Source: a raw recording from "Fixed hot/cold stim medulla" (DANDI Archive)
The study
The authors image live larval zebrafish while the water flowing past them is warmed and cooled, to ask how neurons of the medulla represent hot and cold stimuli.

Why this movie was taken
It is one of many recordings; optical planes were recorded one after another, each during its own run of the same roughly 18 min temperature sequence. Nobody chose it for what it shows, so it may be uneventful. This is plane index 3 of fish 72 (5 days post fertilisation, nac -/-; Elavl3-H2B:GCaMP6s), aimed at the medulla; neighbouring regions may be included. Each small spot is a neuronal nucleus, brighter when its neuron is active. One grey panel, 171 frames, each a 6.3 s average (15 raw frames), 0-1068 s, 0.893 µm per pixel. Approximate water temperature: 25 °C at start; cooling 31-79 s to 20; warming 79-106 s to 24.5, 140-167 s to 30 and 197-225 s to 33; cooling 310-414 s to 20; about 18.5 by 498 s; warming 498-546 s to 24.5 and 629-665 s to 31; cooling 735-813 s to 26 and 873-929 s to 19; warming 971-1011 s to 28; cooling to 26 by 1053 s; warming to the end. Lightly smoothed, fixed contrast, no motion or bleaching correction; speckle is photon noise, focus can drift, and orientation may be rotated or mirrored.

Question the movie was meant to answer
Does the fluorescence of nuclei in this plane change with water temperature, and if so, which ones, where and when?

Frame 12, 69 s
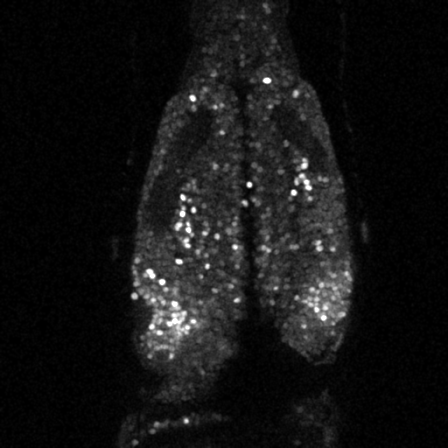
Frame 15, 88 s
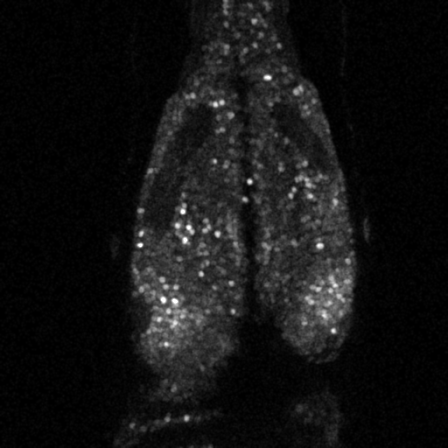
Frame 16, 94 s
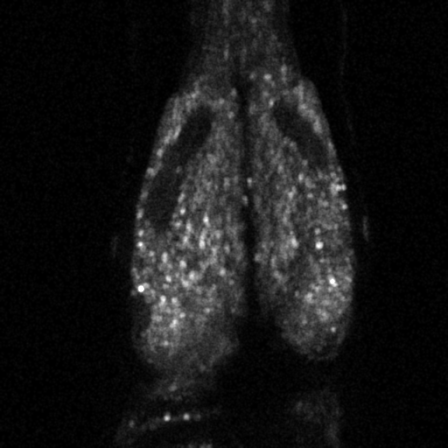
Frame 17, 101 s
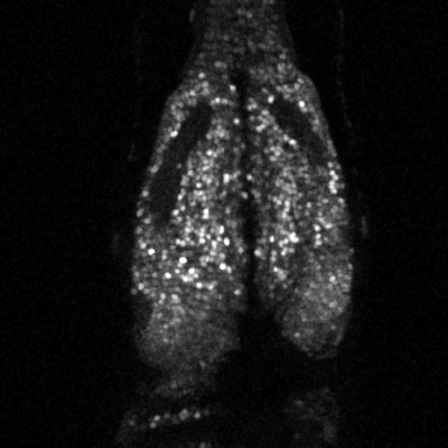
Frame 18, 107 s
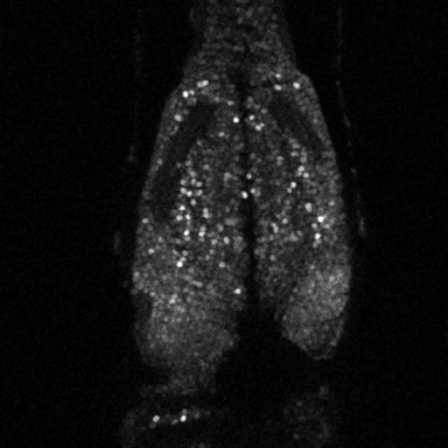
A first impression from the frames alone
Cooling-linked field activity depends on thermal history, not on one temperature. Frames and notes: at about 20 °C with similar depth, the leading field has 26 bright nuclei on cooling (69 s) but 11 on rewarming (509 s). It lights near 24 °C in the first cooling but near 26-28 °C when cooling starts from 31-33 °C. It stays dense through cold holds (484, 942 s) and drops within about 10 s of rewarming onset. Neither a fixed cold threshold nor pure cooling rate gives all three. Inference: a cold signal measured relative to recent temperature, with warming actively suppressing it. The dense packing could suggest granule cells, but identity is a guess.

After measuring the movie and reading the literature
Hindbrain cold cells respond to recent temperature history
In larval zebrafish, most cold-responsive nuclei at the sides of the hindbrain (59 of 64 in the main recording) glow more while the water is cooling than while it is rewarming through the same temperature, so they report cold relative to the recent past, probably by some form of adaptation whose mechanism was not tested.

First, what is not shown. No test here separates a running temperature baseline from simple fatigue of the cells: among 64 nuclei in this plane, 28 are best predicted by the first and 23 by the second, and fatigue wins in planes 4 and 9 when tissue shift is allowed for. In fish 71 adaptation is no better than a fixed threshold with a free lead. Ramp speeds and hold lengths were never varied independently, focus could be matched in one fish only, and the cause, site and cell type are untested.

What is seen is robust. At the broad end of the imaged hindbrain two dense patches of nuclei light up in cold. At 22.5 °C, 59 of 64 cold-responsive nuclei are brighter on cooling than on rewarming in the long bout and 54 of 64 in the last, but only 33 of 64 in the brief first bout. The later-bout loop appears in all five other movies, including two other fish, for example 28 of 31 nuclei in fish 92 and 37 of 37 in fish 71; only among all detected nuclei of plane 15 is the third bout at chance (36 of 65).

Could the processing make it? Averaging 15 frames, smoothing and fixed contrast cannot: they treat both ramp directions alike, and saturation is rare. Missing motion and depth correction can, because tissue moves with temperature, and cold frames of this plane resemble plane 4 at 25 °C. Matching frames by depth across planes 3 and 4 shrinks the effect but keeps its sign: cooling is about 1.2 times brighter in the 40 best pairs, 97.5% of them on the left and 82.5% on the right; at 25 °C the left patch is 0.505 after warmth and 0.453 after cold, the right only 0.567 and 0.550. A slow indicator or bath would push the loop the other way; fixed-threshold fits need cells to lead the water by 12-17 s.

An adapting response predicts a held-out bout better than a fixed threshold in fish 72 and 92 (0.957 versus 0.887 in this plane, 0.900 versus 0.825 in fish 92) and by almost nothing in fish 71 (0.872 versus 0.857). Two of the reader's points need trimming. The long cold hold sags from 155 to 135, though the third is flat, and the shift in onset from 24 to 26-28 °C is partly a raised starting level. The proposed brake by warming improves prediction only in fish 71.

Mouse spinal cold neurons also adapt to steady cold and respond to further drops (PMC8374708). What remains new is a slower, partial version in three larval zebrafish hindbrains. I judge it ordinary sensory adaptation in a new place. Holds and ramps of several lengths, with a depth marker, would settle its form.

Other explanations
(1) Indicator or bath lag on a fixed threshold: predicts brighter rewarming, opposite to what is seen; free fits need a 12-17 s LEAD in all six movies. <3%.
(2) Output fatigue instead of a temperature baseline: not separated. Wins 23 of 64 nuclei in plane 3 and is better in planes 4 and 9 once shift is a covariate. About 25%; also adaptation.
(3) Temperature probe lagging the water at the fish: right loop direction; behind adaptation in 6 of 6 population fits, best for 9 of 64 nuclei; with shift covariates it beats adaptation in plane 9 (0.944 vs 0.931). About 8%.
(4) Focus drift: real and linked to temperature; inflates raw contrasts. Depth-matched comparison keeps the sign but shrinks it; matched only in one fish. About 7% as main cause.
(5) Pure cooling-rate signal: persists through 80 s holds; 0.899 vs 0.955 in plane 3. About 4%.
(6) Warm-driven inhibition added to adaptation: not excluded, helps only in fish 71. 20% that it contributes.
(7) GCaMP brightness changing with temperature, or bleaching: cannot separate equal temperatures or recover late in the run. <3%.

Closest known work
Nearest: PMC8374708 (opened in passages), mouse spinal lamina I projection neurons. Same: central calcium responses to innocuous cooling that decline in steady cold, adapt to the baseline and respond again to a further drop. Differs: mouse spinal cord, mostly fast ramps, adaptation in seconds, peak set by end temperature. Left as new: the same kind of history dependence, slower and partial, in larval zebrafish hindbrain nuclei on slow ramps.
PMC4843090 (opened): insect cold receptors excited by cooling, inhibited by warming; same asymmetry, different animal and level.
PMC10624821 (opened): fly second-order neurons track rate of change while others are non-adapting thermometers.
PMC12151342 (opened in passages): larval zebrafish swim generation depends on the temperature derivative; nothing on this cold field in those passages.
PMC13121368 (opened): no relevant cold data; mentions preoptic work on deviations from optimal temperature.
PMC9831669 (opened): mouse spinal control of cold sensitivity; no such history test in the passages read.

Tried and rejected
Shift-only matching gave no pairs in plane 3 and two in plane 4, both against the claim (114 vs 117, 116 vs 117), and two of two for it in plane 9 and 44 of 44 in fish 92; replaced by image-based depth matching. Within-plane 25 °C contrast rejected as sole evidence because focus differs. Fish 71 windows in a check ran outside its temperature range; redone in a check. Warm inhibition as a required term rejected in five of six movies. Baseline adaptation versus output fatigue tested per nucleus and left undecided. Guessed paper ids wrong or unavailable. Granule-cell identity not testable.

